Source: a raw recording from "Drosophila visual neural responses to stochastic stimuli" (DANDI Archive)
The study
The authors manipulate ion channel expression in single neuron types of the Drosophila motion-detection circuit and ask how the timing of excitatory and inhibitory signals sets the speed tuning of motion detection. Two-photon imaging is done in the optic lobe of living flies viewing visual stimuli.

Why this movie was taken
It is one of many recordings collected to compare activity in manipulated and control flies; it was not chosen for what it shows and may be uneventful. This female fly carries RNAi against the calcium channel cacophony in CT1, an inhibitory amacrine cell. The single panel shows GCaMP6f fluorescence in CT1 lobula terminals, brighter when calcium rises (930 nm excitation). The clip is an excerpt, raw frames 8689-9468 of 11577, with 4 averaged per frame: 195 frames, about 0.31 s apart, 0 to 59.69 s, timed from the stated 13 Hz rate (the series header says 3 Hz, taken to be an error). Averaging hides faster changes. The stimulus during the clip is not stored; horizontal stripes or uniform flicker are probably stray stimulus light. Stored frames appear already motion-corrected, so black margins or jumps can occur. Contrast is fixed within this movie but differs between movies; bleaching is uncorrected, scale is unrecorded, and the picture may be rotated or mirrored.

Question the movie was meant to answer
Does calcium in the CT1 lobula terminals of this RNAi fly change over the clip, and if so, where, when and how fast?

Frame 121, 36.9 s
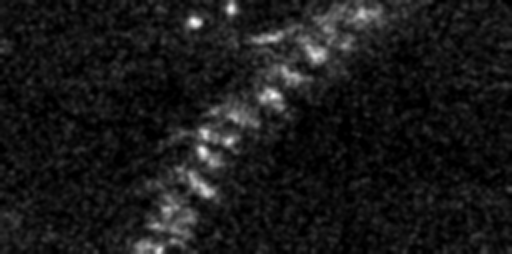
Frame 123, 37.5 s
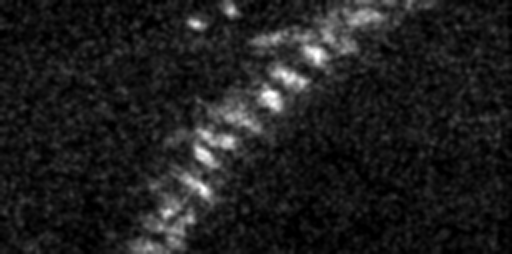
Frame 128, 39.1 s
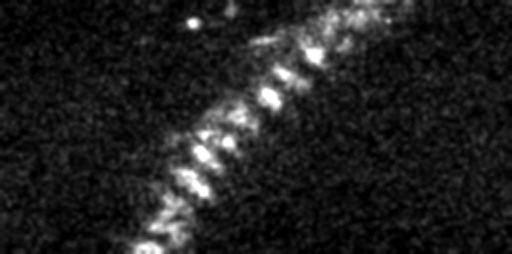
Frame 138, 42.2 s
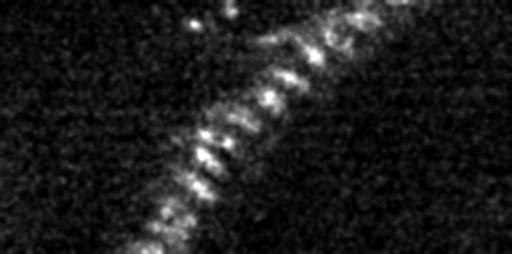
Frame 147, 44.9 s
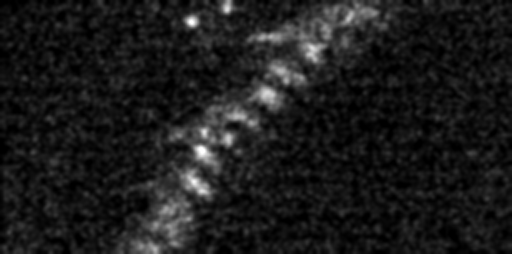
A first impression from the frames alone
One of six repeating calcium responses is about three times larger than the others. Seen in frames: the rise starting at 36.9 s takes the terminals to about twice their low level at 39.1 to 40.3 s, while the other five rises reach roughly 20 to 45% above theirs. The stray-light striping follows the same roughly 5 s on, 5 s off cycle each time, the thin process hardly brightens and the background does not rise. Established: Tm9 and Tm1 excite CT1 terminals in the lobula. Inference: this epoch either carried a much more effective stimulus (speed, contrast, direction or polarity) or coincided with a change in the fly's state. In a cacophony-RNAi terminal it shows that a substantial calcium entry route remains, so the small responses are not set by an indicator or calcium-entry ceiling.

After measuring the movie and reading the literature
One visual response far outgrew its neighbours
In one fly with RNAi against a calcium channel in a visual inhibitory neuron, one of five complete stimulus-locked calcium responses was roughly three to six times larger than the others; whether the stimulus or the fly's state made it large could not be settled.

What cannot be settled comes first. There is no stimulus log, behaviour record or full-length trace, so the cause of the large response is untested; only proxies were available, and they are borderline.

What is seen is clear. CT1 is a wide-field inhibitory neuron whose lobula terminals feed the OFF motion detectors. In this cacophony-RNAi fly the terminals brighten together about every 10 s, when fine background striping vanishes and background luminance begins to fluctuate. One of five complete responses, starting at 36.9 s, averages 0.74 dF/F and peaks at 0.94; other usable epochs average 0.13-0.22. It appears in 8 of 8 terminals and in both band ends. Clipping and stray light are far too small. Averaging four raw frames blurs fast changes but cannot create a seven-second rise. Excerpting does limit the claim: the clip shows about seven of roughly 88 epochs, so the event may not be rare in the full recording. The image is one optical plane, so depth matters.

Two details were missed. The rise has two steps, and during the second, two spots off the band change oppositely, more strongly than anywhere else in the clip. The tissue moved slightly. The movement follows the first step, ends while the terminals are still bright, and by the outside-event relation predicts at most about 10 of the 95 units of the second step, though by extrapolation. It may mark movement of the fly.

For a stimulus cause: all clips fit one clock, two control flies share a frozen flicker sequence, and slow flicker alternates between epochs in both genotypes. In three RNAi flies the three large events, one here and two in another fly, all lie in one slot of a four-epoch cycle: 3 of 5 complete epochs there, 0 of 12 elsewhere. After correction for choosing cycle and slot, p is 0.02 in all movies, 0.07 in RNAi alone and 0.22 without the second fly.

Against it: the same slot is ordinary in this very fly one cycle earlier (0.17 against 0.78), the third RNAi fly has no large event in that slot and shows a rise before epoch onset, and two controls given the same sequence responded differently. I put the stimulus at 45% and fly state at 35%.

Ordinary responses are not at an indicator ceiling; the calcium route and knockdown strength are untested. Brighter control backgrounds forbid a genotype comparison. The nearest opened paper reports shared trial-to-trial gain in other fly visual neurons; what remains new is one more instance, in CT1. The source paper could not be opened, and its record mentions no such event.

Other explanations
1. State- or movement-related gain change as main cause (about 35%). For: the clip's strongest A/B shift accompanies the second step; epoch 65 in the same slot is small; fly 906 rises before epoch onset at about 36 s. Against: 3 of 3 large events begin at epoch onset and share a slot; the first step precedes the shift; frame-to-frame in-plane motion is not raised (2.12 px against 2.67 before). Behaviour not recorded: untested.
2. Spontaneous cell-wide calcium event coinciding with the stimulus (about 14%). For: rare, all terminals, plateau and slow decay. Against: onset-locked in 3 of 3.
3. Depth artefact as main cause (about 5%). For: the A/B shift. Against: first step precedes it, brightness outlasts it, fast slope predicts at most about 10 of 95 units of the second step, process nearly unchanged. A contribution to the second step remains possible because the shift is outside the well-sampled range.
4. Display, saturation or stray light (about 1%): clipping at most 0.4%, background change a few units against about 245 in the terminals.
Corollary about cacophony: the ordinary responses are shown not to be at an indicator ceiling. That a calcium entry route remains is untested: incomplete knockdown, other channels and stores would all fit.

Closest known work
Nearest: PMC9651947 (opened at passages). Fly visual projection-neuron glomeruli show large trial-to-trial gain swings shared across glomeruli, weakly and NEGATIVELY correlated with walking. Same: response size to visual stimuli varies widely and together over sites. Differs: other neurons, known repeated stimuli, walking lowers the response. Left as new: only an instance in CT1 lobula terminals of an RNAi fly, cause unknown.
PMC8371135 (opened at passages): CT1 and Tm9 in the OFF pathway; an activated state reduces Tm9 responses to global stimuli. Same pathway; no outsized CT1 epoch in the passages read; the state effect would be opposite for global stimuli.
PMC7069908 (opened at passages): review, CT1 as band-pass; no variability or RNAi.
PMC7655108 and PMC13643278 (opened at passages): ion-channel localisation in the optic lobe; no CT1 knockdown responses.
PMC13211874 (opened at passages): CT1 mentioned only.
PMC3810598, PMC3411070, PMC4443275 (abstracts in search results only): octopamine or locomotor state alters responses of motion-sensitive tangential cells; other cells.

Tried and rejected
- Selection-corrected slot test: borderline overall (p = 0.02), not significant in RNAi alone (0.07), without this movie (0.09) or without fly 365 (0.22). The uncorrected p = 0.005 without this movie should not be relied on.
- Cycle length: 2 and 6 also explain the flicker alternation; 4 best explains response size; 3 and 5 explain neither. A strict four-epoch cycle is contradicted by epoch 65.
- Background luminance as a direct predictor of calcium: correlations -0.19 to 0.13 at 0-4 frame lags in main; rejected.
- Identical noise in each epoch: rejected. Shared luminance sequence between the large epochs: no consistent correlation.
- More in-plane motion in the large epoch: absent.
- Same stimulus, same CT1 trace in two controls: r about -0.2 to -0.3.
- Frozen-sequence test for 15982442 against 15982758: overlap too short.
- First registration attempt failed on a software argument.

